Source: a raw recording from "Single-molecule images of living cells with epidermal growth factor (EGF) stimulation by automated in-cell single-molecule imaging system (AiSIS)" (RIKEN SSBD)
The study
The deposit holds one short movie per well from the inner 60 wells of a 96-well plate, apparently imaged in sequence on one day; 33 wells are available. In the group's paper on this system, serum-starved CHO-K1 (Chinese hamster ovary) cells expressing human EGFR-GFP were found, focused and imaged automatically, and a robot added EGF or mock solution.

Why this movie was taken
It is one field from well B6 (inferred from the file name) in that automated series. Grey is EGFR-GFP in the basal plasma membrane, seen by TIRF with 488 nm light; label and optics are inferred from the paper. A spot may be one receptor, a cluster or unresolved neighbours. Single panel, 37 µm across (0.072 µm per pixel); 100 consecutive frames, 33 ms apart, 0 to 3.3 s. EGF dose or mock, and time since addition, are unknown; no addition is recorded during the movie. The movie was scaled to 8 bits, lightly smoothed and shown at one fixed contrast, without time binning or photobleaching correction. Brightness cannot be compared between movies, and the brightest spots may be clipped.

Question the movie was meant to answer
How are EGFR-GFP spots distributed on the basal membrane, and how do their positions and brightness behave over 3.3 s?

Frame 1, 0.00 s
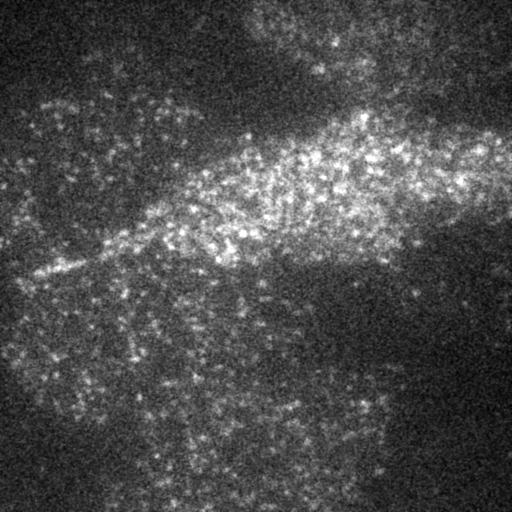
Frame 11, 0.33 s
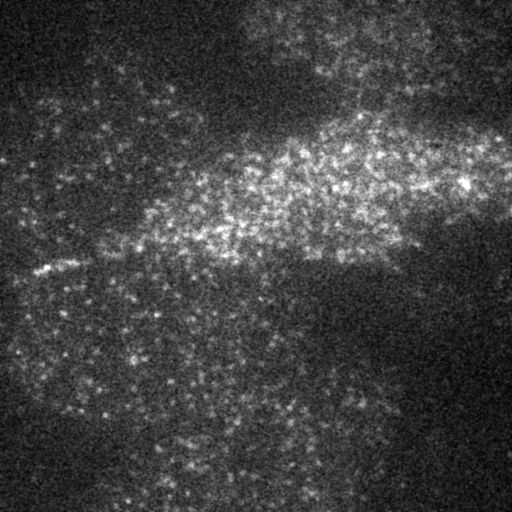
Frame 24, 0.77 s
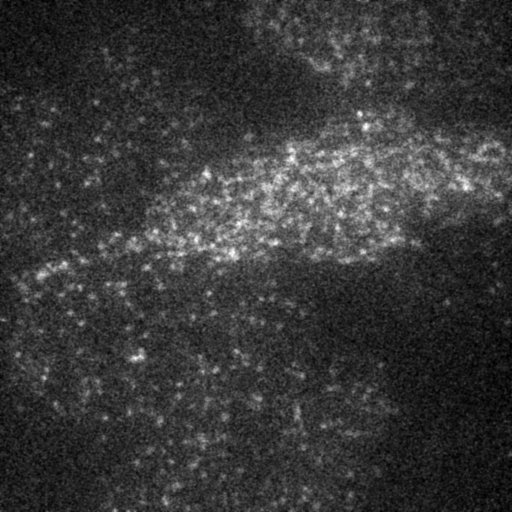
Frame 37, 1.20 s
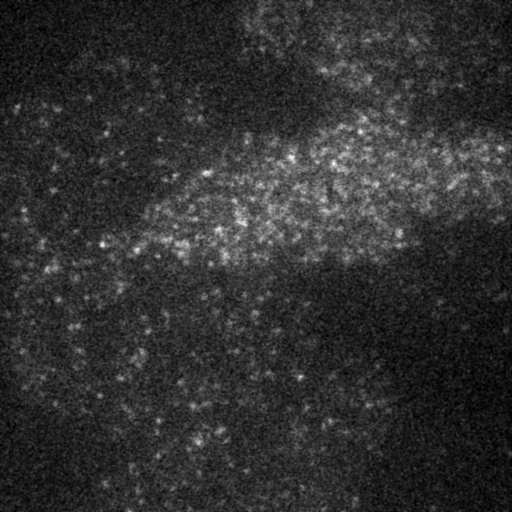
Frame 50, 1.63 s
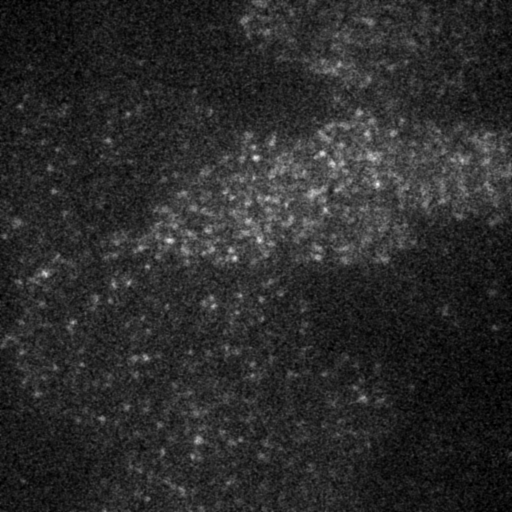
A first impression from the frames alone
A small set of margin sites is reoccupied by EGFR-GFP across the whole movie. The sheets show more recurrent sites than the two in the summary. One site midway along the margin holds a spot at 0.00, 0.07, 1.03-1.30, 1.60-1.67, 2.23, 2.43-2.50, 3.00 and 3.30 s. A second, about 2 µm farther along, is seen at 1.03-1.10, 1.50-1.67, 2.07, 2.43-2.50 and 3.00 s. A third, toward the narrow end, is seen at 0.63-0.83, 1.10-1.30, 1.50, 1.97-2.33 and 2.63-2.73 s. The flare near 1.30 s, described earlier as a separate passing event, appears to fall on the first site. A freely diffusing receptor at about 0.1 µm²/s would leave such a spot in tenths of a second, so the place seems to outlast each visit. Inference: a long-lived structure (adhesion, coated pit, fold or edge protrusion) catches different receptors in turn. A held receptor that blinks could look the same.

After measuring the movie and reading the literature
Receptor spots recur at fixed cell-edge places
In one cell, a few tiny fixed places on the edge light up with growth-factor receptors again and again over three seconds, probably because small stubs of membrane stick out there, although a weak docking place cannot be ruled out.

What is seen: in one cell of one movie, three named places on the upper edge hold EGFR-GFP in about 60-75% of frames, with gaps between visits. Two, about 2 um apart, are clean; the point between them is occupied in one frame of 100. The third is closer to continuous and lacks a spot at three of its fifteen listed times. The 1.30 s flare belongs to the first site. Drift is negligible.

Is this more than chance? Where spots occur along the outer margin in the first half of the movie predicts the second half with r = 0.82-0.89; shifting one half gives at most 0.33. Freely diffusing receptors simulated beside a plain edge gave at most 0.37 in 16 runs. The edge therefore has lasting structure over 3.3 s. Not every test agrees: the most occupied place exceeds the shuffled 95% level in only one of four versions, and 62 other places in the field have comparable occupancy, so the margin is not unique.

What the sites are is untested, because no membrane, clathrin or adhesion marker was imaged. I prefer small membrane stubs or folds for the first two. They protrude in averaged images, and the first retains extra light in frames without a detected spot. Receptors there take ordinary short steps, and brightness memory is no longer than at matched places, which argues against tight, lasting capture.

The checks also weakened my own case. Elongated positions and reduced spread over three frames, which I first took as signs of a small enclosure, are ordinary among matched places. Residual light is one-sided at site 2 and absent at site 3. Only 13 of 48 simulated bare stubs match both the occupancy and the brightness seen, and real repeatability exceeds every stub run. Extra membrane, a simplified simulated edge, or real enrichment could fill that gap. I lower the stub reading to about 50% and raise weak trapping to about 22%. Blinking of held receptors is unlikely but lacks a direct reference.

The first reader was right that the places outlast visits. That different receptors are caught in turn is not shown: arrival of different receptors is plausible, capture is optional. Sites one and two covary weakly (r = 0.39, P = 0.03), and site two is almost dark for its first 0.7 s; a moving protrusion could contribute.

The nearest opened paper shows that membrane shape alone can make proteins look clustered; EGFR trapping in coated pits is also known. The source passages read do not report this pattern. What remains new is a small, single-cell example of edge places refilling within seconds.

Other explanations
A. A weak trap or enriched place that catches different receptors (adhesion, coated pit): about 22%. For: fixed place, repeat filling, peak 104 against about 40 for a typical sparse spot, higher repeatability and brightness than most bare-stub simulations. Against: ordinary short-step mobility and brightness memory. These make tight, long binding unlikely but do not exclude brief capture. No marker to test it.

B. One or a few held receptors that blink: about 5%. For: a gap alone cannot tell return from blinking, and no GFP blinking reference exists here. Against: positions move by pixels within and between visits; site 2 is almost dark at the start and then filled for about 2.5 s. Spots b1/b2 are tighter and may be held.

C. Chance crossings with no fixed structure: about 5%. For: 62 comparable places elsewhere; maximum occupancy beyond the null 95% in only 1 of 4 shuffles. Against: plain-edge r at most 0.37 in 16 simulations, real 0.82-0.89; calibrated plain edges peak at about 57-63 frames on average.

D. A moving protrusion tip, or height change in the TIRF field: about 12%. For: site 2's late appearance; sites 1-2 covary, r = 0.39, P = 0.03 against random interior pairs, marginal among several pairs examined. Against: correlation with global contrast fluctuations only 0.06-0.07, which does not exclude local height change.

Remaining about 6%: other or mixed causes.

Projection, averaging and excerpting: time averages alone could make stationary blobs from scattered visits, and the first reader saw selected frames. The main test uses spots in all 100 single frames, so neither creates the repeat pattern. Smoothing (sigma 0.8 px) and the PSF can merge neighbouring receptors into one spot. Basal TIRF projects membrane height, so a fold can look like extra receptors.

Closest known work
Nearest, PMC11217499 (opened, passages): folds, protrusions such as filopodia, and edges make randomly distributed membrane proteins look clustered in SMLM and TIRF. Same proposed cause; it uses a DiI membrane marker with CD59 and transferrin receptor. Left as new: only the sub-second refilling of a few EGFR edge places, in one cell, without a marker.

PMC4648588 (opened, passages): EGFR switches between free, confined and immobile, and aggregates in clathrin-coated pits even without ligand. Nearest for the trap rival; here receptors still move at the sites.

PMC6076334 (opened, passages): source system; D 0.11 before and 0.051 um2/s after EGF. My D of 0.11 does not identify this well's treatment.

PMC11548882 (abstract only): transient visits of EGFR to PI(4,5)P2 nanodomains. PMC10170156 (abstract only): EGFR confinement in tetraspanin nanodomains. PMC6325064 (abstract only): non-flat membranes distort apparent diffusion.

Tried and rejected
Position elongation and low three-frame MSD as evidence for stubs: both withdrawn after 62 matched places. First simulation: miscalibrated (interior mean-DoG SD 8.5, real 5.0), superseded by a check (4.7-6.3). Longer residence at the sites: not found. Maximum occupancy: uninformative in crowded bands, replaced by half-to-half repeatability. Global contrast fluctuation: 0.06-0.07. The polynomial edge follows the margin only roughly, so real and simulated r are not perfectly alike; contour bands were a second definition. Linked tracks cannot prove distinct receptors.

